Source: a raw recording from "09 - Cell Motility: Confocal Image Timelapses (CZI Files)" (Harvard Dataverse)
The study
Live cells with a constitutive red fluorescent reporter were imaged hourly in hydrogels (3D culture inferred) for cell tracking. Three conditions, Control, Stiff and CondMed (inferred: untreated, gel stiffening, conditioned medium), each had three gels and three fields per gel, in four sessions. Species, cell type and gel composition are not stated.

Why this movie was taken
It is one recording of that motility collection: CondMed, gel 2, field 1, 37-45 h session. What hour 0 marks, and treatment timing and dose, are unknown. Both panels show one 639 µm field (1.07 µm/pixel; 10x/0.30 confocal). Left, grey: red reporter, maximum projection of 27 planes (nominal step 5.67 µm). Right: the same signal in red over brightfield, middle plane only, which the authors used to track gel drift. There are 9 frames, 1 h apart, over 8 h; file clocks suggest about 2 h later than labelled. Drift is uncorrected, so motion shared by the whole field is gel or stage drift. Cells can brighten or fade by entering or leaving the imaged depth; lack of red does not mean lack of reporter. The brightest parts saturate. Large round outlines in brightfield are unidentified.

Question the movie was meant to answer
Do the cells move or change shape over these 8 hours, and how, once motion shared by the whole field is allowed for?

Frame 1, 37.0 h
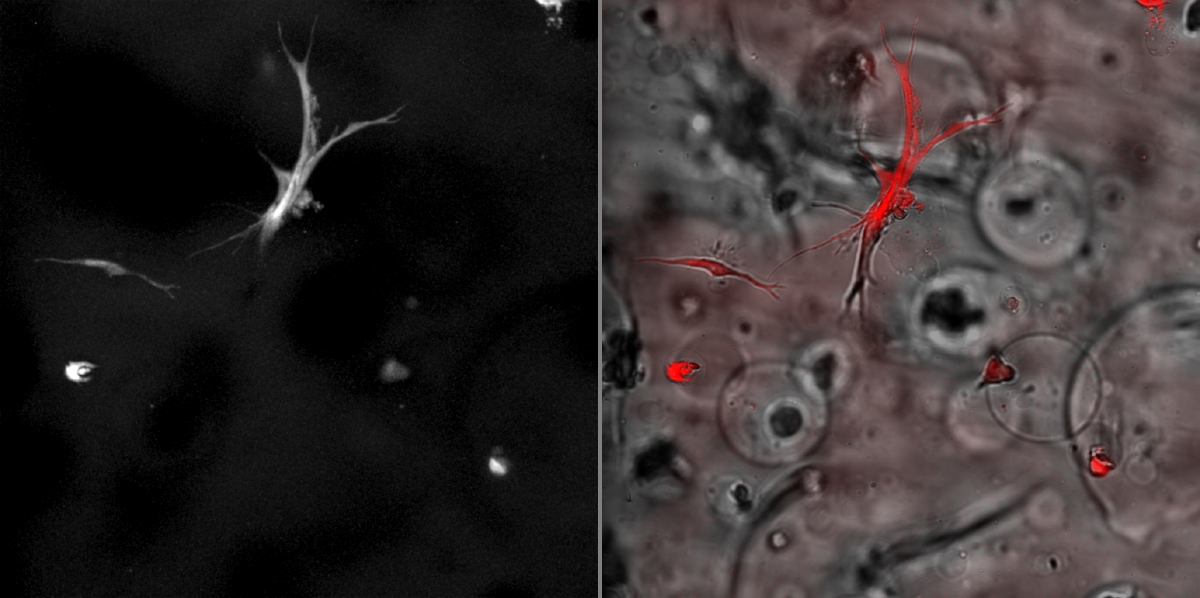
The system is a sparse population of reporter-carrying cells embedded in a hydrogel in conditioned medium. Elongated cells in 3D matrices generally push out actin- and microtubule-supported protrusions, grip the matrix through adhesions, and contract to pull the body along; in a confining gel they must also squeeze through or degrade the network. The movie asks whether these cells do that over 8 hours, or only probe and reshape in place.

At 37 h the cells are in contrasting states. One is highly spread, spanning nearly 300 µm, with two thick, fork-tipped arms on one side of its bright centre and finer processes on the other, so it has no single obvious front. Brightfield shows further branches below that centre with little reporter; they may be its own thin processes or an overlapping, dim neighbour, and the branched shape could itself be more than one cell. Rounded, lobed material clings to its flank, perhaps blebs or shed fragments. A spindle cell, about 160 µm long, is drawn out in two directions, and in brightfield the branched cell's longest fine process ends within about 10 µm of the spindle's fork, though their depths may differ. Other reporter-positive bodies are compact; they could be unspread, rounding or dying. Brightfield also shows a large, dark, many-armed mass out of focus beside the branched cell, one arm passing behind its centre; it lacks reporter, but may be a cell or cluster at another depth. Long processes indicate earlier spreading, but not yet migration.

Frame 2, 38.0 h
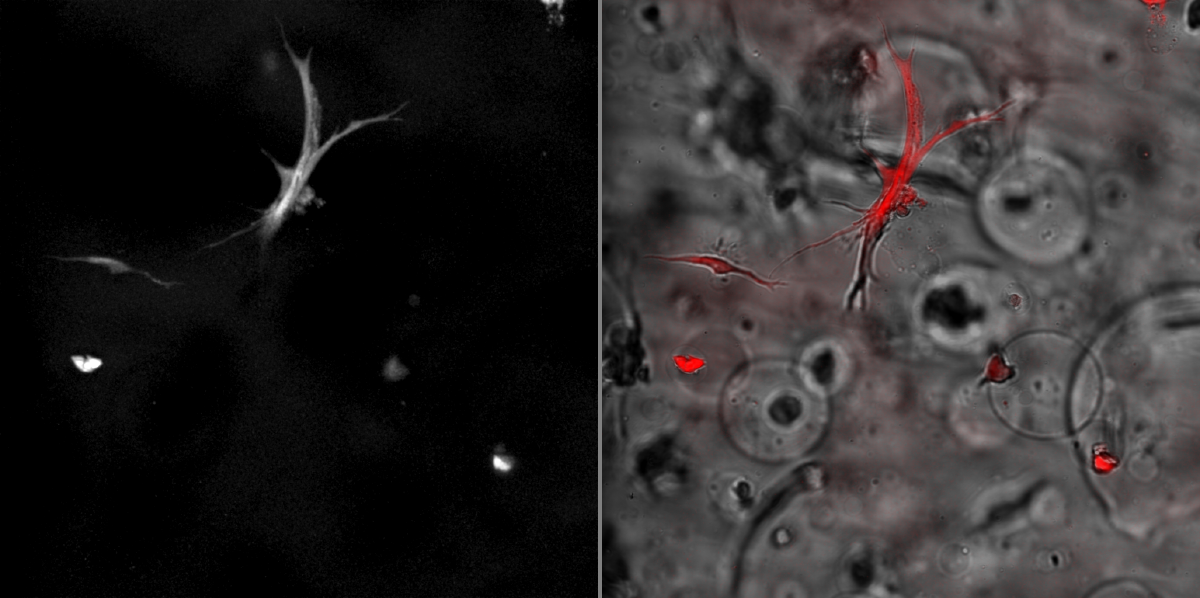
Over this hour the cells mostly reshape in place, resetting their protrusions without clearly moving their bodies. The gel drifted only about 4 µm, and the branched cell's centre moved with it. At the fork of its long arm, one prong holds or lengthens slightly while the other loses its thick outer 30 µm or so, leaving only a faint thread. On the opposite side, a fine process draws in by roughly 10 µm; its reporter shrinks to a stub, but brightfield still shows more than 40 µm of it. The longest fine process holds its tip beside the spindle cell's fork. Such probing probably reflects actin-driven extension where adhesions hold and retraction where they fail. The lobes along the long arm have smoothed, yet the clump beside the centre persists; at hourly sampling it could be renewed blebs or stuck material.

The spindle cell draws in its outer tip by about 10 µm and loses one prong of its fork, with little net body movement. The brightest compact body changes from a crescent to a notched shape, its centre shifting about 10 µm beyond drift, so it is either active or rotating passively.

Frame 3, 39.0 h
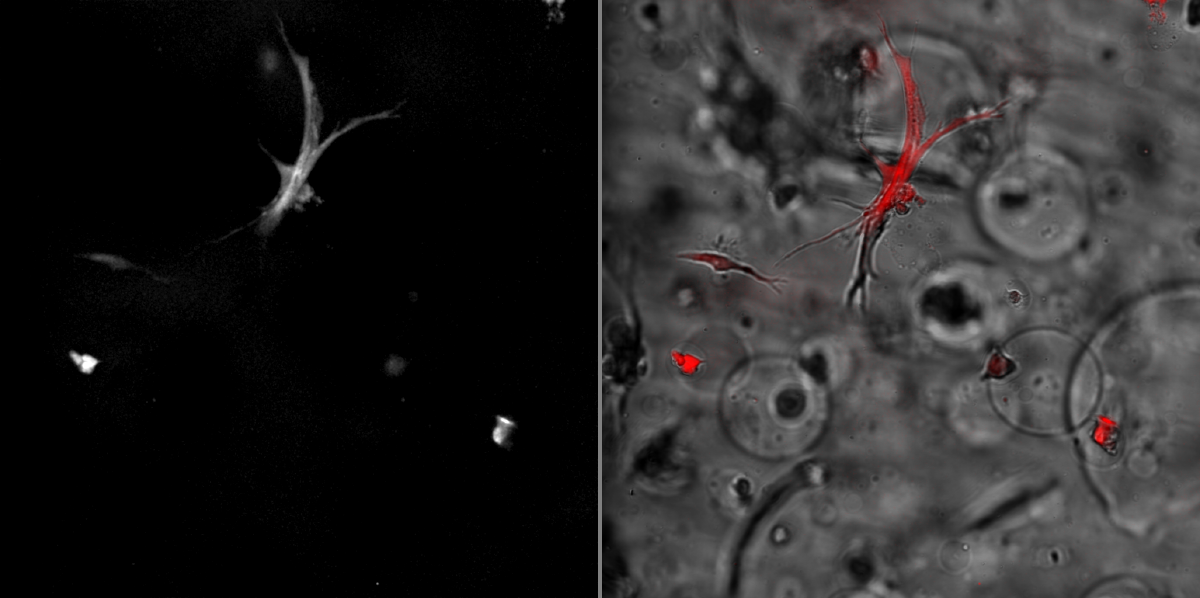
The spindle cell now becomes lopsided. Its outer process, facing away from the branched cell, retracts by about 30 µm, while its body stays put and the opposite end holds and splays again into fine prongs. Losing grip at one end while keeping it at the other is how a mesenchymal cell's trailing end lets go, probably through adhesion release and actomyosin contraction. With no body advance yet, this is polarization or a probe withdrawn, not migration. Its dimmer reporter is not good evidence of thinning, since other signal fades too.

The compact body beside the largest round outline moves about 30 µm, far beyond the roughly 3 µm drift, and stretches into a dimmer body with a bright cap. It could be crawling, or tumbling in a fluid-filled pocket. The other bright compact body stays near its place but gains a separate lobe, so its reshaping continues without clear travel.

The branched cell's centre remains anchored while its thin processes retreat. The one facing the spindle cell backs away by roughly 10 µm, its first clear withdrawal from that neighbour, and the shorter process beside it loses about another 10 µm. Its thick arms hold, so the cell is giving up fine probes, not its main grip.

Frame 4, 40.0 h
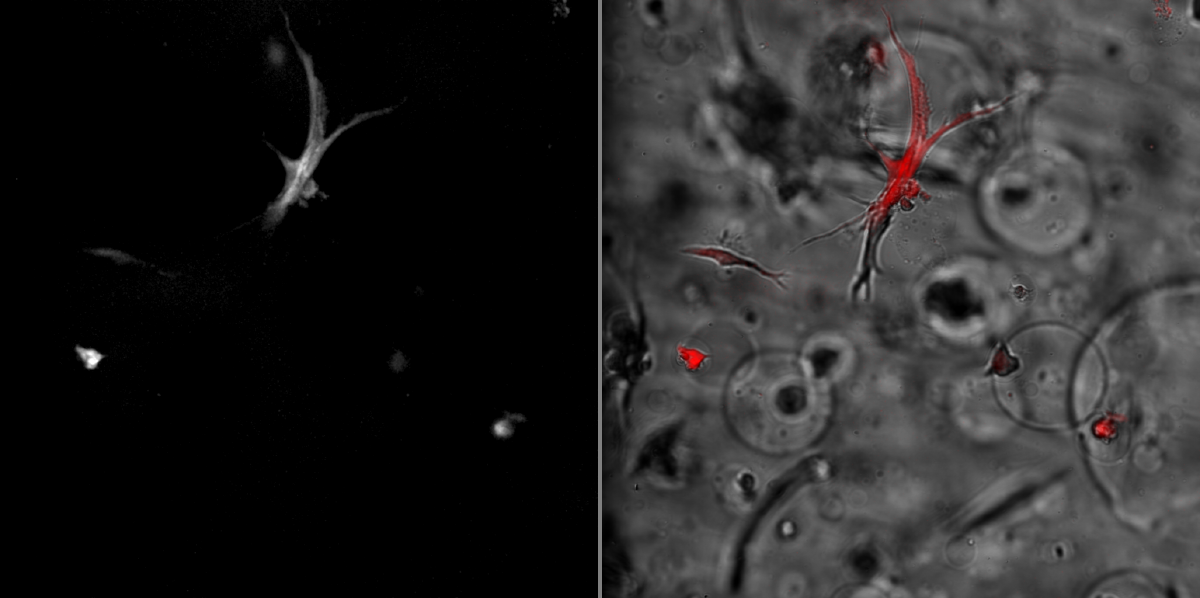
The spindle cell pauses. After last hour's long retraction, both its ends and its body move only with the gel, by about 7-8 µm, and its forked tip still holds near the branched cell. The retraction has therefore not been followed by forward movement of the body, so it still looks like a withdrawn probe rather than a step of migration.

The branched cell keeps its centre and main arms anchored, but its fine process toward the spindle cell shortens by roughly 10-15 µm beyond drift in brightfield, probably as weak adhesions give way. The reporter fades there too, but signal falls elsewhere and focus has shifted, so fading alone proves little. The flank lobes keep nearly the same arrangement; since blebs usually turn over within minutes, stuck material or fragments now seem likelier.

The compact body by the largest outline stops travelling, but rounds up with a thin side extension. It remains within a small round outline, which favours shifting or tumbling in a pocket over sustained crawling.

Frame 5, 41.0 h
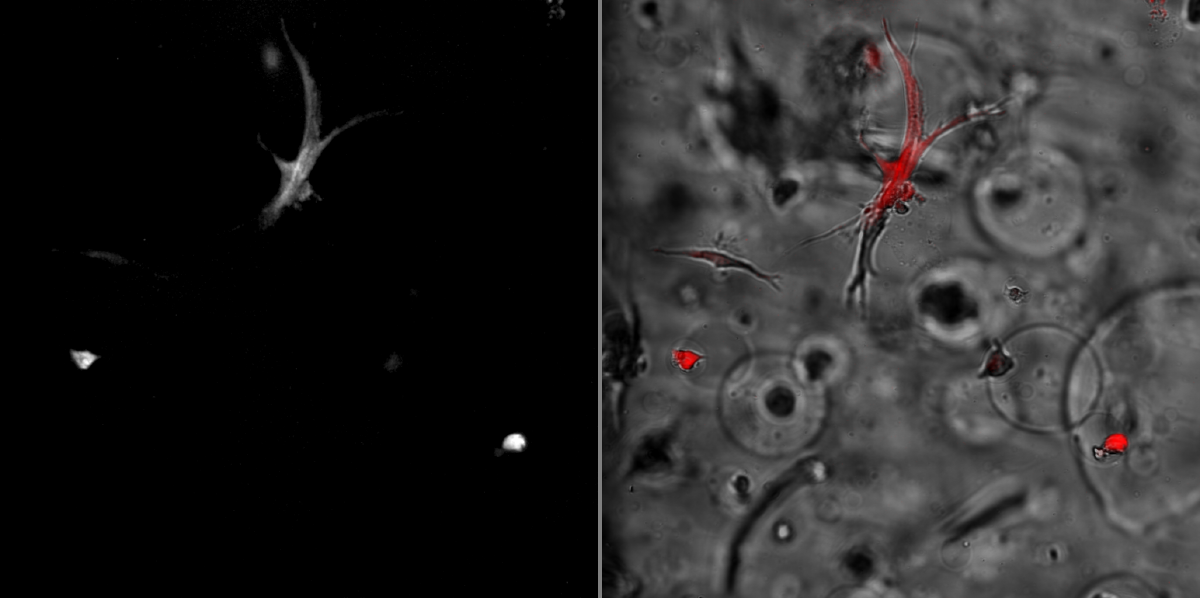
The spindle cell regrows the process it had withdrawn. Its outer tip extends by about 20-25 µm beyond the roughly 6 µm drift, while its body and opposite forked end move essentially with the gel. This recovers most of the length lost two hours ago, so the earlier retraction was not a trailing end letting go; the cell is extending and withdrawing a process around an anchored body. New actin-supported growth into the matrix is the probable driver.

The branched cell's centre also holds. Its fine process toward the spindle cell thins at the end, the dark part receding by 5-10 µm while a faint tip remains near its previous place, so contact looks no closer. Its other fine process on that side now collapses to a stub, losing most of its last 20 µm. It has withdrawn steadily since the start, so this probe is being given up rather than cycled.

The compact body by the largest outline moves again, by more than 20 µm, and becomes a smooth mass beside a reporter-poor, rough-textured piece. It brightens only back to about its level of 37-39 h, so this does not show condensation; turning within its pocket or returning into the imaged depth would also fit. Contraction or early death with fragmentation remains possible, and directed crawling unsupported, since it stays inside the same small outline.

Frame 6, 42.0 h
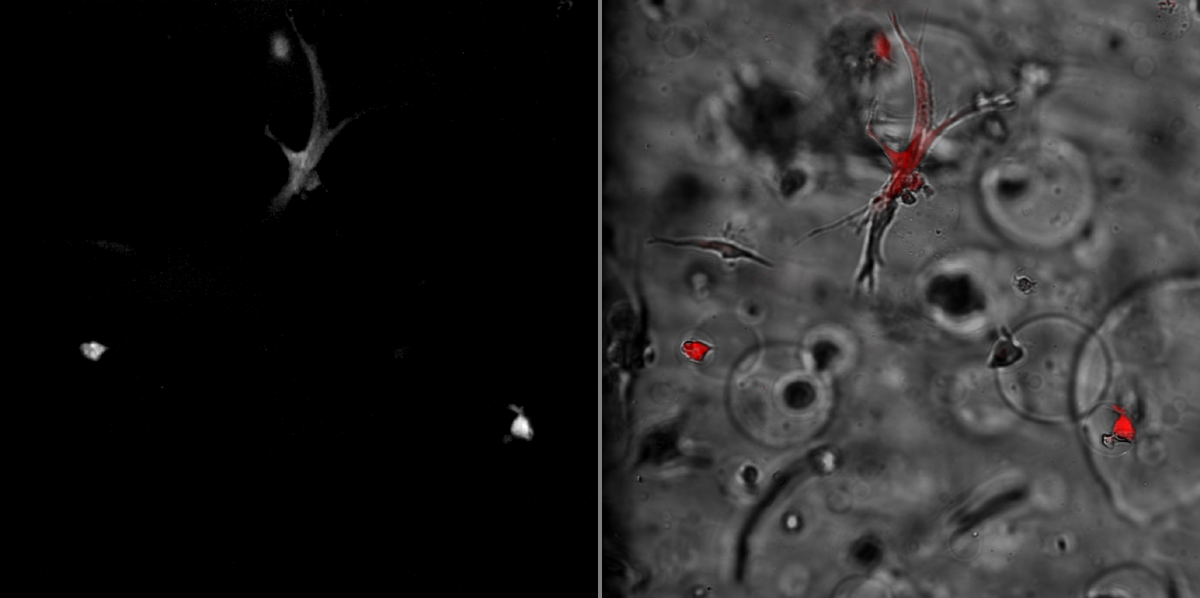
The spindle cell now shifts its two ends in the same direction for the first time. Its inner end, facing the branched cell, loses its splayed prongs and withdraws about 15-20 µm, while its outer tip advances roughly 15 µm, both after allowing for gel drift of about 13 µm. Adhesions probably released at the inner end while actin-driven growth continued at the outer. This could be the start of a step away from the branched cell, but the body has not followed, so migration is not yet shown.

The branched cell stays anchored. Its fine process has nearly stopped shortening, and its outer arm persists in brightfield where the reporter fades, so that fading is not retraction. The dark, out-of-focus mass beside it loses the arm that pointed away from the branched cell, while its arm behind that cell's centre remains.

The compact body by the largest outline puts out a new thin projection, its centre shifting only about 6 µm, while the rough piece beside it moves only with the gel. The projection reaches the same part of the pocket's edge as the bright cap at 39 h and the side extension at 40 h, perhaps an attachment site. Renewed reshaping suggests an active cell and weakens early death, though tumbling or fragmentation remains possible.

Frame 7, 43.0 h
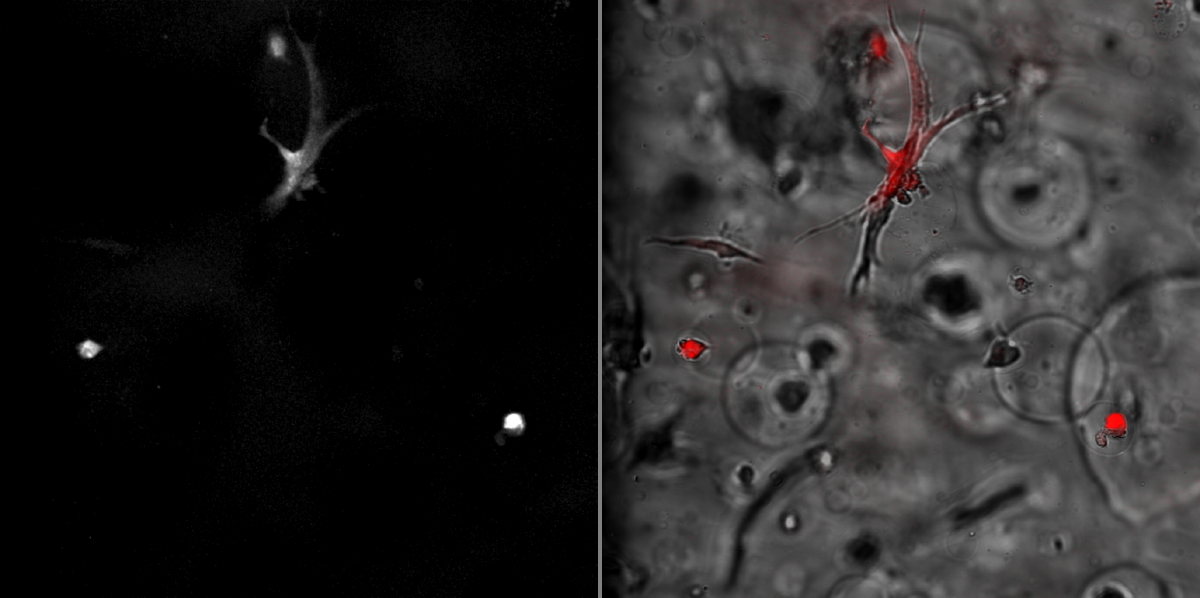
The spindle cell does not follow through on the possible step it began last hour. Its body moves only with the gel, by about 4 µm. Its inner end gives up perhaps another 5-8 µm, while its outer tip makes no further advance and may slip back slightly. The cell is therefore shortening a little around an anchored body, so last hour's matched shift now looks more like uncoordinated protrusion and release than the start of migration.

The branched cell also stays anchored. Its fine process is nearly steady. The second prong on its long arm, already faintly present in brightfield, becomes thicker, through regrowth or a focus change. One prong of its lower fork shortens.

The dark mass beside it now loses its longest arm, the one that crossed behind the branched cell's centre. The branched cell does not shift in response, so if the two were mechanically linked, the pull was small against the cell's own grip. Serial loss of arms suits a contracting, detaching cell or cluster, though its identity is unknown.

The compact body by the largest outline loses its thin projection and rounds into a smooth ball, its centre shifting about 7 µm as the shape changes. Cortical contraction after detachment is plausible, but rounding before death or division, or tumbling, would also fit. Its brightness says little about condensation, because other signal and the diffuse haze change too.

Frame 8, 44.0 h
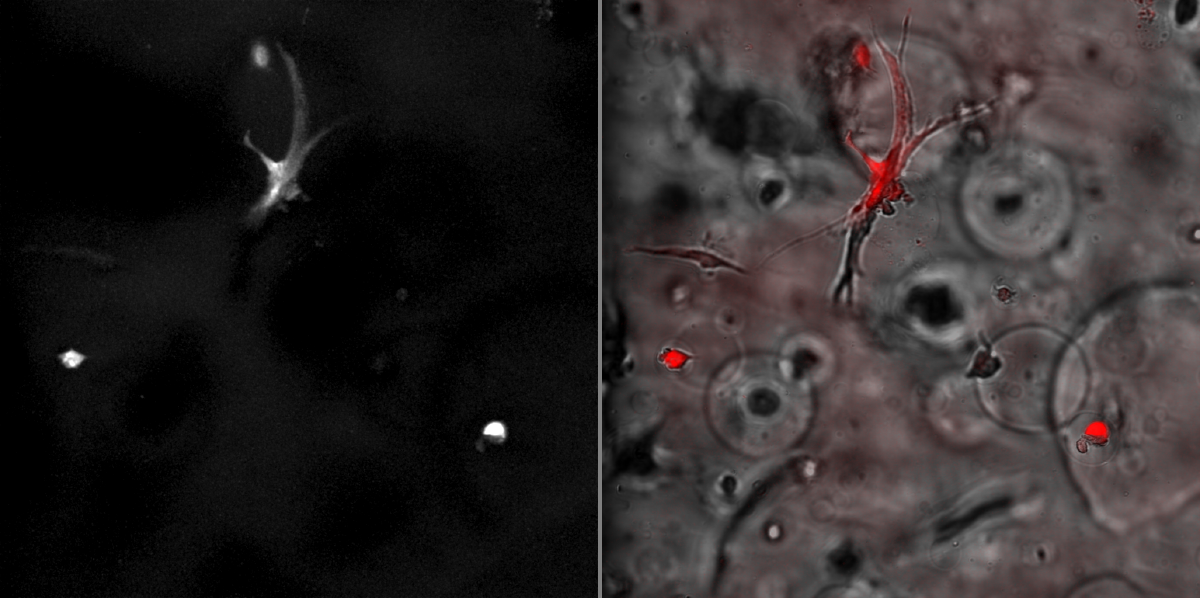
The branched cell reverses its long retreat toward the spindle cell. Its fine process lengthens by roughly 20-25 µm after allowing for about 20 µm of gel drift, while the spindle's facing tip moves only with the gel. The gap between them narrows from about 40 µm to roughly 10 µm, but contact is not shown. The new stretch is thin and ends almost exactly where the process reached at 37-38 h, suggesting actin-supported regrowth along its old track, perhaps a path of lower resistance. Part of the gain could be a thin distal end entering the brightfield plane. The earlier withdrawals therefore look like reversible probing rather than permanent loss of that side, and growth toward a neighbour does not by itself show attraction.

The branched cell's lower fork regains its second prong, and the thickened prong of its long arm becomes stronger while its partner thins; its centre and main arms stay anchored. The spindle cell keeps its length and position, so its possible step remains unfulfilled. The dark mass loses its connection to a small dark body beneath it and draws back somewhat from the branched cell.

The ball by the largest outline becomes a flat-sided dome without travelling beyond drift. Reshaping, or rotation showing another side, would fit; division is not seen.

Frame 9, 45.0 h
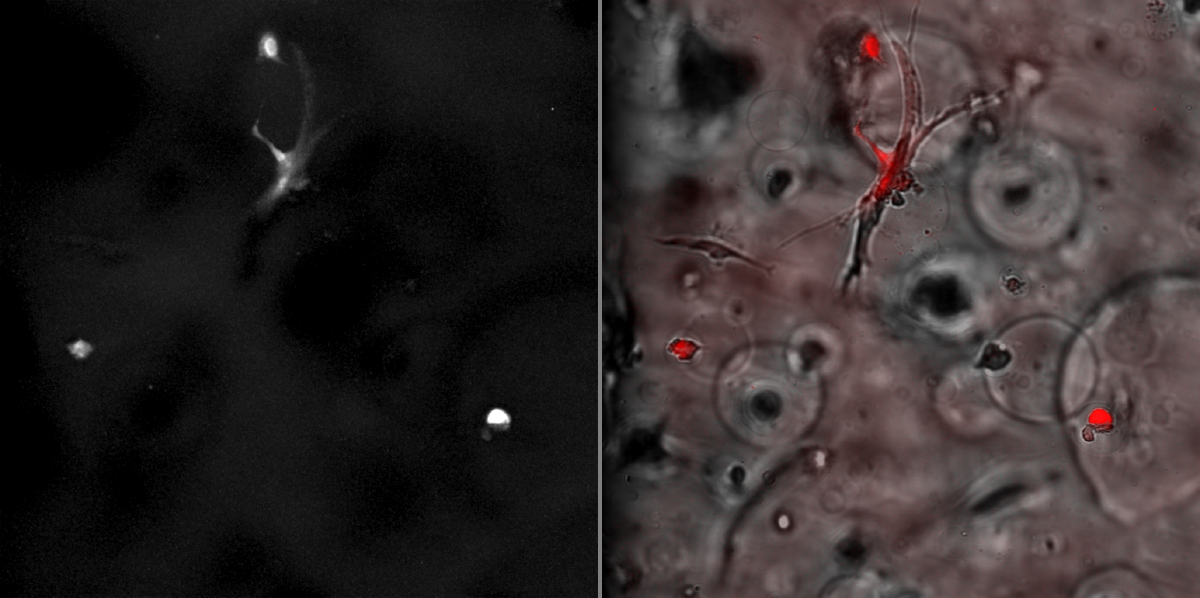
The largest movement of the recording now occurs outside the labelled cells. The dark, out-of-focus mass that lost its arms over the preceding hours jumps about 50 µm away from the branched cell, beyond a gel drift of about 13 µm, and compacts, uncovering a round outline it had covered. This looks like elastic recoil or contraction after the last attachments gave way, as in a detaching cell or cluster; a loose clump being carried off would also fit.

The spindle cell reverses the coordinated shift it made at 42 h. Its outer tip withdraws by about 20 µm, while its inner end, facing the branched cell, regrows by roughly 20 µm and splays into a small fork. The body moves only with the gel, so the earlier shift was not the start of a step. Probably, adhesions near the body hold while actin growth and release alternate between the ends.

The branched cell's fine process shortens by about 10-15 µm, giving up much of last hour's gain. The two tips lie roughly 20 µm apart without visible contact, though a focus shift could hide a thin end. Its centre and flank clump stay put. The dome by the largest outline keeps its shape and shifts about 7 µm together with its attached piece.

Over these 8 hours the in-focus spread cells remodel protrusions around anchored bodies, without net migration. Only the compact body, within its small outline, and the unidentified mass clearly travelled.

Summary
The in-focus spread cells behave like mesenchymal cells in a confining matrix: they extend and withdraw processes around bodies that stay put. Elsewhere, such cycles depend on actin-driven growth, adhesion turnover and contraction, and in pliable collagen gels adhesions tend to slip and retract rather than support travel (PMC4643399); none of this was labelled here. The branched cell keeps its centre and main arms for 8 hours. Its fine process toward the spindle cell starts almost at that cell's fork, backs off by about 30 µm between 39 and 43 h, regrows to the same spot at 44 h, then loses much of that by 45 h. A second fine process on that side shortens steadily and is gone by 42 h. The spindle cell withdraws its outer process by about 30 µm at 39 h and regrows most of it at 41 h. At 42 h both its ends shift away from the branched cell, and at 45 h both shift back. It finishes about 30 µm shorter, its body displaced only with the gel. The compact body by the largest outline travels at 39 and 41 h, reshapes with small shifts otherwise, and never leaves a round outline about 55 µm wide. Whether it crawls, tumbles or is dying is unresolved. An out-of-focus, many-armed dark mass loses its arms between 42 and 44 h and jumps about 50 µm by 45 h.

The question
Partly answered. The cells do change shape: the spindle cell's ends (38, 39, 41, 42, 43 and 45 h) and the branched cell's fine processes (38-45 h) change by roughly 5-30 µm per hour beyond shared drift. Neither spread cell's body shows net migration, because both move with the gel around them. The compact body ends about 33 µm from its start, but confinement to one small outline leaves active migration unproven. The dark mass moves farthest, but is unidentified. Depth was not tracked, hourly frames miss faster steps, and few cells were present. One field cannot show whether conditioned medium caused this behaviour; that needs the full set of Control and Stiff fields.

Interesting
1. Reporter fades in the spindle cell and the branched cell's arms while their brightfield outlines persist, yet the short side branch and a body near the upper arm brighten by 43-45 h. Another CondMed field from this session also has some parts fading while others brighten, and in that field and a Control field, as here, the diffuse haze falls and returns. A shifting imaged depth is therefore likelier than bleaching or reporter loss alone. Individual z-planes and a second stable dye would test it.

2. The "branched cell" may be several cells. Its lower branches stay reporter-poor throughout, and by 44-45 h one short side branch outshines the long arms. Confidence is low to moderate, since depth could produce the same pattern. Nuclear and membrane labels in high-resolution stacks would test it.

3. The dark mass releases its arms one after another and then jumps in a single hour, as a contractile cell or cluster would when its last grip fails. Confidence is low: it is out of focus and shows no reporter. Deeper stacks every few minutes, with beads to read gel strain, would separate recoil from a drifting clump.

4. The spindle cell's ends change oppositely at 42 and 45 h, one growing as the other withdraws, which could mean they compete through tension or limited membrane or actin. Confidence is low, because at 39 and 41 h essentially only the outer end changed. Cutting one process with a laser would show whether the other responds.

